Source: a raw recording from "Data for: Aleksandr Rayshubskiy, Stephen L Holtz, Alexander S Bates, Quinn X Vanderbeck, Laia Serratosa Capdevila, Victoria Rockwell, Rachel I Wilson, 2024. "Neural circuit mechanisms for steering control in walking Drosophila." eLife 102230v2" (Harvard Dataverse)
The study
The paper concerns neural control of steering in walking Drosophila. This deposit holds 177 two-photon trials of the central complex, from four experimental and four control flies. File labels suggest GCaMP6f in E-PG compass neurons (60D05), with pump puffs (presumably ATP) meant to activate P-EN1 neurons through the ATP-gated channel P2X2; controls lack the P-EN1 driver. All of this is inferred.

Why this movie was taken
It is one trial of that collection, apparently made to test the effect of P-EN1 stimulation on E-PG activity; it was not chosen for its content. The fly is alive, inferred to be tethered on a ball; walking is not shown. Top: green, channel 1 (inferred GCaMP6f); magenta, red detector, source unknown. Bottom: green dF/F of the same field, black-red-yellow-white for 0 to 2.4, baseline each pixel's 20th percentile. The neuropil is not named (possibly the ellipsoid body, seen obliquely). 250 frames, 0.2421 s each, 0 to 60.5 s; inferred puffs at 22.7 and 60.2 s, the second just before the end. Each frame averages 3 volumes of 16 planes, so depths overlap; smoothed, no motion correction, so movement can alter dF/F. Scale and orientation unknown.

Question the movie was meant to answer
Does the green signal change over the trial, where and when, and is any change related to the puffs?

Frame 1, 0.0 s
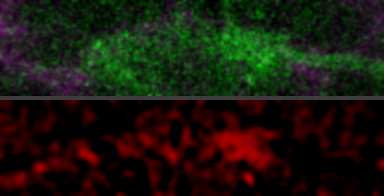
The neurons thought to carry GCaMP6f here are E-PG cells, the fly's compass neurons. In other work, they tile the ring-shaped ellipsoid body with their arbors and send axons to the protocerebral bridge and gall. Recurrent excitation and broad inhibition confine their activity to one "bump", whose position tracks heading. P-EN1 neurons receive this activity in the bridge and return it to the ellipsoid body with an angular offset, so asymmetric P-EN1 drive during a turn pushes the bump around. The ATP puffs should open P2X2 channels in P-EN1 cells and test whether that input moves or re-forms the bump.

Before any puff, calcium is already uneven across the population: both flanks of the arched neuropil carry GCaMP signal, but dF/F forms its largest coherent patch on just one, the flank joined to a lateral band, possibly a neurite tract. This moderate elevation, well below the top of the scale, is probably a spontaneous bump. The band itself shows little dF/F, so its brightness is mostly resting fluorescence. Weaker scattered patches, including some on the opposite side, are hard to separate from noise. Overlapping depths prevent assigning a compass angle, and one frame cannot show whether the bump is stable, moving or displaced by tissue motion.

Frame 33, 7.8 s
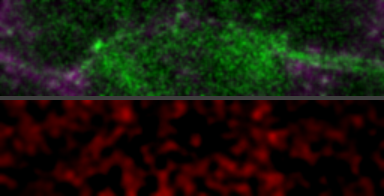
Before any puff, E-PG calcium rises and falls on its own rather than holding a steady bump. The patch on the flank joined to the lateral band is gone by 0.5 s. At 1.0 s a wider strip rises closer to the midline, reaching the crest of the arch, and fades by 1.5 s. A compact rise returns on the flank from 4.4 s, strongest near 5.1 s, then falls into the background by about 6 s. At 7.8 s only scattered, weak dF/F remains, although resting GCaMP fluorescence still marks both flanks.

The bright landmark on the opposite flank and the lateral band keep their positions around 5.1 s, so a sideways tissue shift is unlikely to explain that rise; movement in depth is harder to exclude, especially during the first second or so, when the landmark looked dim and blurred.

In other work, E-PG bump amplitude varies with angular velocity (PMC5440168), so this flank may be briefly recruited during movement. The strip nearer the midline after the flank emptied would also fit a bump moving to neighbouring arbors, or partly hidden by overlapping depths. Any puff response must exceed these spontaneous transients.

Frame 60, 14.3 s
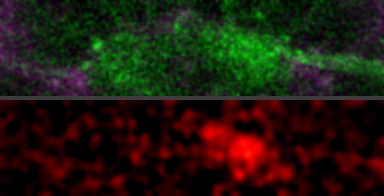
E-PG calcium surges again on the flank joined to the lateral band, still more than 8 s before the first inferred puff, so this is spontaneous activity. At 14.3 s a compact dF/F patch, with a smaller one toward the midline, has risen from background at 13.8 s, so the arbors ignited within about half a second. The raw GCaMP signal brightens there too, while the opposite flank shows no matching rise. That local rise suggests a bump, probably from recurrent excitation among neighbouring E-PG cells with inhibition elsewhere. The opposite landmark holds its position but looks softer, so a depth shift may contribute.

Earlier, a clear but modest rise occupies this flank from 8.0 to 8.7 s, at least as extensive as the one at 5.1 s. As it fades, weak dF/F appears across the arch at 10.0 to 10.7 s and on the far flank at 10.7 to 11.2 s. A bump travelling from one flank to the other could do this, but the later steps barely exceed noise and vanish by 12.1 s.

My earlier amplitude criterion was too narrow: P-EN1 drive could shift a bump without strengthening it, so timing and position matter too.

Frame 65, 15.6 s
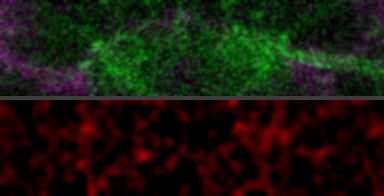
The E-PG surge peaks and then collapses in place, completing another spontaneous transient about 7 s before the first inferred puff. At 14.6 s its dF/F is strongest and the two patches have merged into one oblique strip, from near the midline toward the lateral edge of the same flank. Neighbouring arbors were probably recruited together, as expected for a bump several cells wide. The patch then weakens to a faint haze by 15.3 s and is lost in background at 15.6 s, while resting GCaMP fluorescence still outlines both flanks.

This roughly 1 s decline probably combines falling E-PG drive with calcium clearance and GCaMP6f decay. No comparable patch appears elsewhere, so travel across the visible arch is unsupported, though a move to depth-hidden arbors remains possible.

The opposite landmark alternates between compact and smeared while the patch fades steadily, making the depth shift suggested at 14.3 s a less likely main cause.

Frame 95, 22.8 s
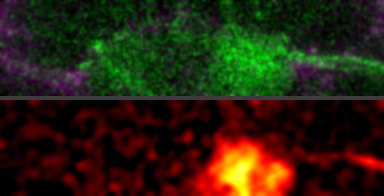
The E-PG population fires its strongest burst so far, starting with the first inferred puff at 22.7 s. On the flank joined to the lateral band, dF/F is still at background at 22.6 s, in the frame that spans the puff, and one frame later is a broad two-lobed patch well above any earlier transient. Raw GCaMP brightens with it, and the opposite flank stays at baseline. The burst is centred in the lower arbors of the flank, whereas the surge at 14.6 s lay near the upper rim.

Beforehand, weak dF/F lay across the crest and the far flank at 16.0 to 17.3 s, while the favoured flank was at its floor; a faint bump may have moved there, although the overlapping depths make small shifts possible too. A weak, fluctuating rise then returned to the favoured flank and its midline side from 18.9 to 21.1 s, strongest near 20.7 s, and was gone by 22.4 s.

P-EN1 cells opened by ATP would excite E-PG arbors, and recurrent excitation with broad inhibition could concentrate that drive into one large bump. The tight onset and the new site make a puff response probable, though one coincidence does not exclude a spontaneous surge.

The outer lateral band also gains dF/F. Only its upper strand brightens, so the band looks thinner; this is probably calcium in one group of E-PG neurites.

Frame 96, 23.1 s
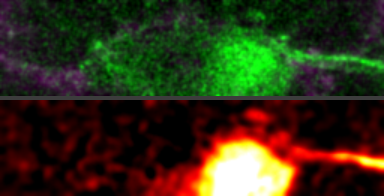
The E-PG response is still building about 0.4 s after the inferred puff. In one 0.24 s step, the two active lobes on the favoured flank fuse into one mass that exceeds the top of the dF/F scale, so its true peak is hidden. Raw GCaMP brightens too, to nearly three times its resting level, while the opposite flank stays at baseline. Such one-sided growth fits strong P-EN1 drive to a subset of E-PG cells, amplified by recurrent excitation while inhibition restrains the rest, though inhibition is not shown directly. In other work, optogenetic activation of P-EN cells evokes calcium rises in E-PG neurons (PMC5440168).

Calcium now also rises along almost the whole visible lateral band, again mainly in its upper strand, while the lower strand keeps its resting brightness. That selectivity points to activity in particular E-PG neurites, possibly running toward the gall, rather than to movement of the whole bundle. The size of the burst favours a puff response over a spontaneous surge, but a single puff cannot settle it.

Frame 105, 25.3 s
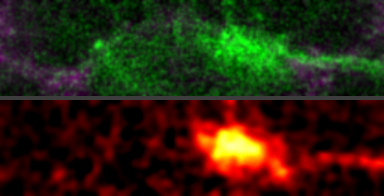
The E-PG burst reaches its widest extent about 1 s after the inferred puff, then does not simply fade: the active zone shifts along the favoured flank. From 23.6 to 23.8 s calcium still exceeds the scale, and a weaker skirt spreads along the lower edge of the visible neuropil past the midline to the start of the far side. By 24.3 s that skirt has gone and the peak just drops below the top of the scale, while the flank as a whole stays strongly active. At 24.8 s the part nearer the upper rim of the arch brightens again while the lower edge empties, and by 25.3 s one smaller, still strong patch lies along that rim, with more activity on its midline side.

Uniform GCaMP6f decay would not produce that regional rebrightening. More likely, a bump is moving to neighbouring E-PG arbors, as offset P-EN1 input could cause, though turning could too. The upper far flank stays at baseline, and its landmark barely moves.

The upper strand of the lateral band and a small spot above the flank, probably neurites, also peak near 23.8 s and dim as the lower arbors empty. A separate stalk above the upper rim gains dF/F from 24.5 s, as the bump arrives below it. Different neurites thus follow different arbors, as expected if distinct E-PG cells take over in turn. The band then looks blurrier mainly because its bright strand fades back into the bundle.

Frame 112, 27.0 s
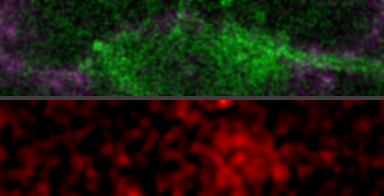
The E-PG burst now collapses along the upper rim of the arch, after a last small shift toward the midline. Its dF/F stays strong at 25.5 s. By 25.8 to 26.0 s the lateral arbors have dimmed most while the midline side holds up, so the activity is centred slightly nearer the midline. It narrows to a weaker oblique strip by 26.2 s and is only a faint, diffuse haze on the same flank at 27.0 s. Raw GCaMP dims there too, leaving the two flanks more alike, and no patch forms on the far flank.

This decline over about 1.5 s probably reflects waning P-EN1 drive, with recurrent excitation no longer sustaining the bump, plus calcium clearance and GCaMP6f decay. Movement into depth-hidden arbors remains possible. Because the midline side gained nothing new here and merely faded later, this last shift says less about a moving bump than the rebrightening before 25.3 s.

The lateral band's dF/F fades by 26.2 s although its resting fluorescence persists, as expected if those neurites fell quiet along with the arbors. The burst lasted roughly 4 s, longer than the earlier spontaneous transients, which modestly favours a puff response.

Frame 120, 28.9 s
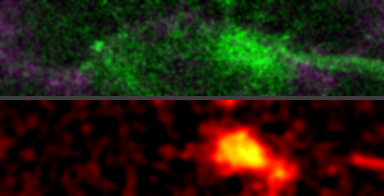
The E-PG population ignites again about 6 s after the inferred puff, with no new puff recorded. The leftover haze on the favoured flank thins from 27.2 s and is hardly visible by 28.2 s, though the flank has not quite returned to its pre-puff level. By 28.7 s calcium has returned there as a broad patch with a smaller lateral lobe, and at 28.9 s it climbs well up the dF/F scale without exceeding it. Raw GCaMP brightens there too, the far flank shows no rise, and its landmark stays in place, so sideways motion is a poor explanation. The outer lateral band and the stalk above the upper rim also gain dF/F, again suggesting shared activity in E-PG neurites; the spot that lit during the first burst stays near background.

The new bump sits on the arbors between mid-flank and upper rim, and the lower arbors that dominated the puff-associated burst stay quiet. Recurrent excitation probably re-formed the bump where the last one had ended, perhaps triggered by walking or turning. Lingering ATP or altered P-EN1 excitability could contribute, and the residual haze means that weak carry-over cannot be excluded. A strong burst can therefore arise without a puff, but it differs in site from the burst at 22.8 s.

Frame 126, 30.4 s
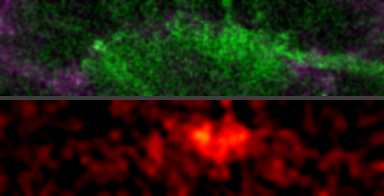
The second E-PG burst peaks, then its activity shifts toward the midline as it fades, again with no puff recorded. Calcium reaches about the top of the dF/F scale in a small core at 29.4 s, and the lateral lobe, strongest at 29.2 s, weakens first. From 29.9 s, arbors on the midline side brighten while the core declines. The core drops sharply after 30.1 s, leaving a weak patch at 30.4 s whose strongest point lies on that midline side.

That late local gain suggests E-PG drive passed partly to neighbouring arbors, perhaps as the fly turned, with falling drive and GCaMP6f decay dimming the rest. The far flank's landmark stays in place, so sideways motion is unlikely, although depth overlap limits how far a shift can be traced.

The stalk above the upper rim is active from 29.4 to 30.6 s and joins the patch below it, strengthening the neurite reading. It is a different process from the small spot that lit with the lower arbors just after the puff, which stays near background now. Because position shifts here some 7 s after the puff, the similar shift at 25.3 s is weaker evidence for puff-driven P-EN1 input.

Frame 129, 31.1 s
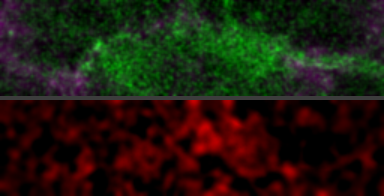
The second E-PG burst now dies down, and the activity that had shifted toward the midline goes no further. Between 30.4 and 30.6 s, both the midline-side core and its lateral neighbour lose dF/F. By 30.9 s the patch has broken into weak fragments extending back along the favoured flank, and at 31.1 s only a faint haze remains there. Raw GCaMP now looks nearly even across the two flanks.

Recurrent excitation has probably fallen below what sustains a strong bump, and calcium clearance and GCaMP6f decay finish the decline. The far flank shows only diffuse, noise-level dF/F, so a handover across the arch is unsupported, though depth-hidden arbors could still be active. Its landmark smears from 30.9 s, so a depth shift may add to the fragmentation.

The midline-side arbors remain the more active part of the haze, so the handover to neighbouring arbors proposed at 30.4 s stays plausible, although it went no further than the crest. The whole burst lasted about 2.5 s, shorter than the one at the puff.

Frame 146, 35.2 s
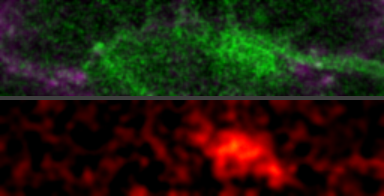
The E-PG population re-forms a bump on the favoured flank about 12.5 s after the inferred puff, but not before a weaker one near the crest. Calcium gathers along the upper rim at 31.8 s and by 32.3 s spans the crest and the upper favoured flank, with a core about as strong as the pre-puff surge at 14.6 s and weak patches just beyond the midline. It is gone by 33.0 s. This is a small bump in its own right, shifted toward the midline. From 33.5 to 34.3 s weak, diffuse dF/F lies on the far flank while the favoured flank is low, possibly a faint bump carried across the arch, though it hardly exceeds noise. The favoured flank stays near noise through 34.7 s, begins to rise at 35.0 s and has a strong, compact patch by 35.2 s, near mid-scale, with a matching rise in raw GCaMP.

Recurrent excitation has probably reignited the same arbors, perhaps during a movement bout. Recurrence this late makes direct ATP drive less likely, though a lasting circuit change remains possible. The lateral band shows little dF/F, so neurite calcium does not rise as clearly as in the two large bursts. Subtle reshaping of the red-channel tissue and the far flank suggests a depth shift, but hardly explains so local a rise.

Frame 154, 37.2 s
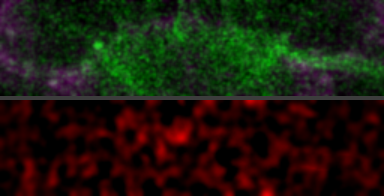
The third large post-puff E-PG burst peaks, recruits arbors toward the midline, then collapses. Calcium in the main patch climbs until 35.7 s without reaching the top of the dF/F scale, and the outer lateral band gains a little dF/F with it. At 36.0 s the patch is already weaker and a second core appears on its midline side. At 36.2 s two weaker cores remain; by 36.4 s both ends of the patch are similarly active, so the bump has broadened and wavered rather than travelled cleanly. It is only haze at 36.9 s and background at 37.2 s.

The midline-side gain resembles that at 29.9 s, which supports a brief handover between neighbouring E-PG arbors. It recurs over 13 s after the puff, so ongoing circuit dynamics or turning are likelier causes than direct ATP drive. The rapid end probably reflects lost recurrent drive plus calcium clearance and GCaMP6f decay.

The weak spot left near the crest coincides with a thin midline process that comes and goes in raw GCaMP, so a depth shift may explain it.

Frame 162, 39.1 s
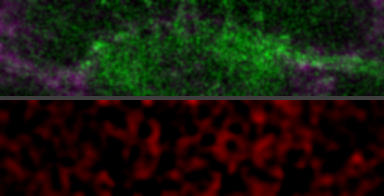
The E-PG population fires another brief bump on the favoured flank, about 15 s after the inferred puff. Calcium is at background at 37.4 s, gathers faintly at 37.9 s, and forms a broad patch with a small lateral spot at 38.1 s. By 38.4 s the patch is compact and strongest, near mid-scale, and raw GCaMP brightens with it. It is weak at 38.9 s and lost in noise at 39.1 s. The far flank shows no matching rise and its landmark stays near its place, so sideways motion is a poor explanation.

Recurrent excitation probably ignited these arbors without holding them active, and calcium clearance plus GCaMP6f decay shaped the fall. The lateral spot vanishes before the main patch peaks, but one frame is too little to infer travel.

At about 1 s, this transient resembles the pre-puff one at 14.3 s. The post-puff bursts have become shorter, which could mean a fading puff effect, but changing movement or chance would look the same.

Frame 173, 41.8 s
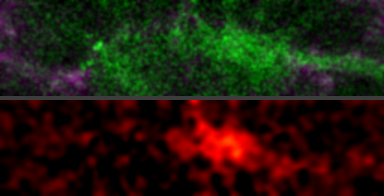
The E-PG population builds a new bump on the favoured flank about 19 s after the inferred puff, this time spreading toward the midline as it grows. Calcium stays at noise level from 39.6 to 40.8 s, then a compact patch appears by 41.3 s. By 41.8 s it has strengthened to about mid-scale and reaches the crest of the arch, with raw GCaMP brightening along the same flank.

Recurrent excitation probably reignited these arbors and recruited their midline neighbours. Earlier midline-side gains came near or after a peak, when fading elsewhere could exaggerate a shift; here the original patch stays active, so this is broadening rather than a handover. A turn could bias it, but walking is not shown.

A thin strand of dF/F now climbs from the crest beside the midline process, which may be an active neurite, although a depth shift could also reveal it. The far flank shows no rise. This broad, still-active bump weakens the fading trend I suggested at 39.1 s.

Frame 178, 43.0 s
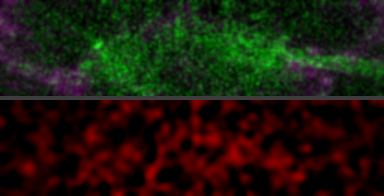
The E-PG bump sharpens before it dies: at 42.0 s calcium concentrates into one core on the favoured flank, brighter than at 41.8 s but within the dF/F scale, while activity at the crest of the arch weakens. Recurrent excitation probably strengthens the core while inhibition suppresses its edges. The spread toward the midline that I called broadening at 41.8 s was therefore brief.

A small midline-side core stands out at 42.3 s, but by 42.5 s only a weaker oblique strip remains. The last haze lies farther laterally at 42.8 s and is background at 43.0 s, so the bump does not travel steadily toward the midline. Falling drive, calcium clearance and GCaMP6f decay fit this collapse in about 1 s.

The strand at the crest vanishes by 42.0 s, weakening my active-neurite reading there. Instead, the stalk above the upper rim, which was active in the bursts at 25 and 29 s, lights again directly over the core, suggesting a neurite that belongs to these upper-rim arbors. The far landmark stays in place through 42.5 s, so sideways motion explains little.

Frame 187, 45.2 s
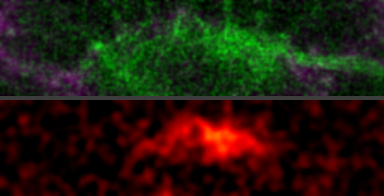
The E-PG population builds another bump about 22.5 s after the inferred puff, and this one extends beyond the crest of the arch. Calcium first rises weakly across the crest and favoured flank at 43.7 s, then stays faint and patchy through 44.7 s. By 45.2 s it has climbed to about mid-scale in a core on the midline side of that flank, with a weaker arm reaching over the crest to the start of the far flank. Raw GCaMP brightens at the core.

Recurrent excitation probably hovered near ignition before taking hold in these arbors and their neighbours. A turn could have placed the bump closer to the midline, but the rest of the far flank stays at baseline and nothing shows travel.

The stalk above the upper rim flares at 44.5 s, when the bump is weak and the far landmark dims. It could report early activity in that neurite, but a depth shift may explain some of its brightening here, and could also exaggerate the new bump's reach.

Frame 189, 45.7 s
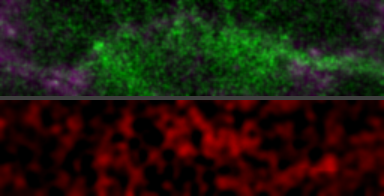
The E-PG bump collapses in place within about 0.5 s, and its reach across the crest of the arch goes first. By 45.4 s the weaker arm toward the far flank has sunk into noise, while the core on the midline side of the favoured flank stays compact but dimmer. By 45.7 s only weak fragments remain there, and raw GCaMP looks more even across the two flanks.

Recurrent excitation probably failed soon after igniting these arbors, with the weakly driven edge falling below detection before the core. A drop this fast is plausible for GCaMP6f if drive ended abruptly. No patch appears on the far flank and its landmark holds its position, so a handover across the arch is unsupported. The extension beyond the crest I stressed at 45.2 s was therefore fleeting, and weak evidence for a turn.

A small dF/F spot on the lateral band at 45.7 s could be neurite calcium, but the band also looks slightly reshaped, so motion may explain it.

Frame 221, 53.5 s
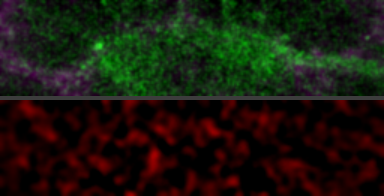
The E-PG population falls into a quiet spell on the favoured flank, with no strong bump in any frame between 46.9 and 53.5 s. The last fragments are gone by 46.9 s, and by 48.4 s much of that flank reads lower than its surroundings, at or below its own baseline. Raw GCaMP stays similar on both flanks. Recurrent excitation is probably below ignition, perhaps because the fly is still. In other work, the heading signal persists even when the fly stands still in darkness (PMC9477501), so a bump may instead sit in depth-hidden arbors or elsewhere in the ring. The far flank does read slightly higher than the favoured one, most at 47.1 to 47.4 s and 50.3 s, but it stays diffuse and weak. Its landmark tends to brighten along with it, so a small depth shift could contribute.

A weak patch on the favoured flank's midline side at 52.2 s, gone by 53.5 s, could be a failed ignition but barely exceeds noise.

The pre-puff recording had similarly quiet seconds, around 12 to 13.8 s and 17.5 to 18.5 s, so this lull could be a return to that state as a puff effect wanes, or ordinary variation. It is the longest such lull so far. The lateral-band spot from 45.7 s is gone by 46.9 s, leaving its origin unresolved.

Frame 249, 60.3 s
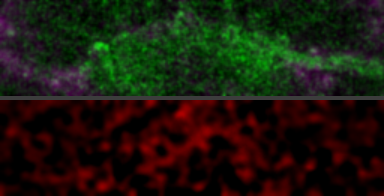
The E-PG population stays without a strong bump up to the second inferred puff, but one weak bump forms at the crest of the arch. dF/F returns faintly to the favoured flank and its midline side at 55.9 to 56.6 s. At 57.1 s a compact patch lies across the crest, reaching from the upper favoured flank to the start of the far flank, about as strong as the weaker pre-puff transients. It shifts back toward the favoured flank at 57.3 s, leaves diffuse dF/F near the crest at 57.8 to 58.6 s, and is gone by 59.3 s. Raw GCaMP brightens at the crest too. Recurrent excitation probably ignited arbors near the midline only briefly, as it did at 45.2 s.

At 60.3 s the favoured flank is at noise level, with only a faint band across the crest and no matching bump in raw GCaMP. The far landmark has smeared, so a depth shift or noise is as likely as early recruitment. This frame spans the inferred puff at 60.2 s, so P-EN1 cells have had almost no time to recruit E-PG cells and raise GCaMP6f fluorescence. The frame spanning the first puff was just as quiet, so this one says nothing against a puff effect.

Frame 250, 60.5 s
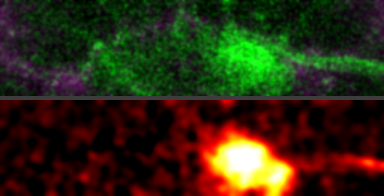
The E-PG population erupts within about 0.3 s of the second inferred puff. On the favoured flank, dF/F jumps in a single 0.24 s step from noise level to a large bump that exceeds the scale, with a strong lateral lobe. Raw GCaMP brightens sharply there, to about two and a half times its resting level, and calcium rises along the outer lateral band too, probably in E-PG neurites.

ATP-driven P-EN1 cells probably excited these arbors, with recurrent excitation amplifying the bump. The burst again fills the lower and lateral arbors of the flank, which took part in the first puff-associated burst but stayed quiet in every burst between. The far flank shows no rise; its raw GCaMP does not dim beyond its usual scatter, so inhibition there is not visible.

Both inferred puffs are now followed by off-scale bursts with lateral-band activity, each appearing in the first frame after the one that spans the puff. The shared latency and site substantially strengthen the link. Puff timing is still inferred, mechanical effects are not excluded without controls, and the recording ends before any later shift or decay can be seen.

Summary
E-PG neurons encode heading as a local calcium bump, thought to be sustained by recurrent excitation and broad inhibition and shifted by offset P-EN1 input. In this trial (identities inferred), clear bumps form and collapse repeatedly on one flank of the arched neuropil, the one joined to the lateral band, or between it and the crest.

Before the first inferred puff, weak to moderate transients occur at 0-1, 5, 8.5, 14.3-14.6 and 19-21 s. A much larger burst begins in the first frame after the puff (22.8 s), exceeds the dF/F scale by 23.1 s in the lower arbors of the flank, spreads past the midline along the lower edge at 23.8 s, concentrates along the upper rim by 25.3 s and is haze by 27.0 s. Without another recorded puff, further bursts follow around 29, 32, 36, 38, 42 and 45 s, on mid-flank, upper-rim or midline-side arbors. From 46.9 to 60.3 s only a weak crest bump at 57.1 s appears. At 60.5 s an off-scale burst returns to the lower and lateral flank. The far flank shows at most faint, diffuse rises (for example 16-17 s), usually when the favoured flank is low; depth shifts could contribute.

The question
Yes, GCaMP changes strongly, mainly on one flank, and the largest changes are very probably puff responses. At both inferred puffs, 22.7 and 60.2 s, the frame spanning the puff is quiet and the next holds a burst in the lower flank, off-scale with lateral-band calcium (23.1 and 60.5 s). No other burst here recruits those lower arbors; even the one at 29.4 s, which nearly reaches the top of the scale, stays nearer the upper rim. In two other trials of this fly (9 and 22), all nine puffs are likewise followed within about 1 s by an off-scale burst in the same part of the flank, even when the bump was elsewhere. In two control flies, 15 puffs evoke no consistent rise: fly 02 has vigorous bumps that ignore the puffs, and fly 03 shows little activity at all. This supports dependence on the P-EN1 driver, but it compares one experimental fly with two controls, puff site and dose are not recorded, and the recording stops just after the second puff.

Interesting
1. Puff-associated and spontaneous bursts share a flank but not the same arbors. Puffs light the lower flank, while the other bumps lie near the upper rim or crest. The puff site probably reflects which P-EN1 cells the pipette reaches; the spontaneous bias may reflect heading, since in trial 9 bumps also visit the opposite flank. I am confident of the difference in site, unsure of the cause. Puffing opposite bridge glomeruli and imaging the whole ring with walking recorded would test this.

2. After the first puff, bursts recur for over 20 s, then nearly stop. This could reflect lasting excitability, residual ATP or a walking bout. The recurrence is clear, but a puff origin is uncertain because similar transients came earlier. Comparing burst rates across puffed, control and no-puff trials, with walking as a covariate, would separate these.

3. Different neurites light with different arbors. The upper strand of the lateral band and a spot above the flank peak with the lower arbors just after the first puff, while a separate stalk above the upper rim is active when the bump sits below it (25, 29 and 42 s). The band gains most in the off-scale bursts and little in moderate ones, where smaller signals may escape detection. I am moderately confident of the coupling, but not of the cells' identity or whether the band runs to the gall. Single-cell tracing and fast, motion-corrected imaging would test it.

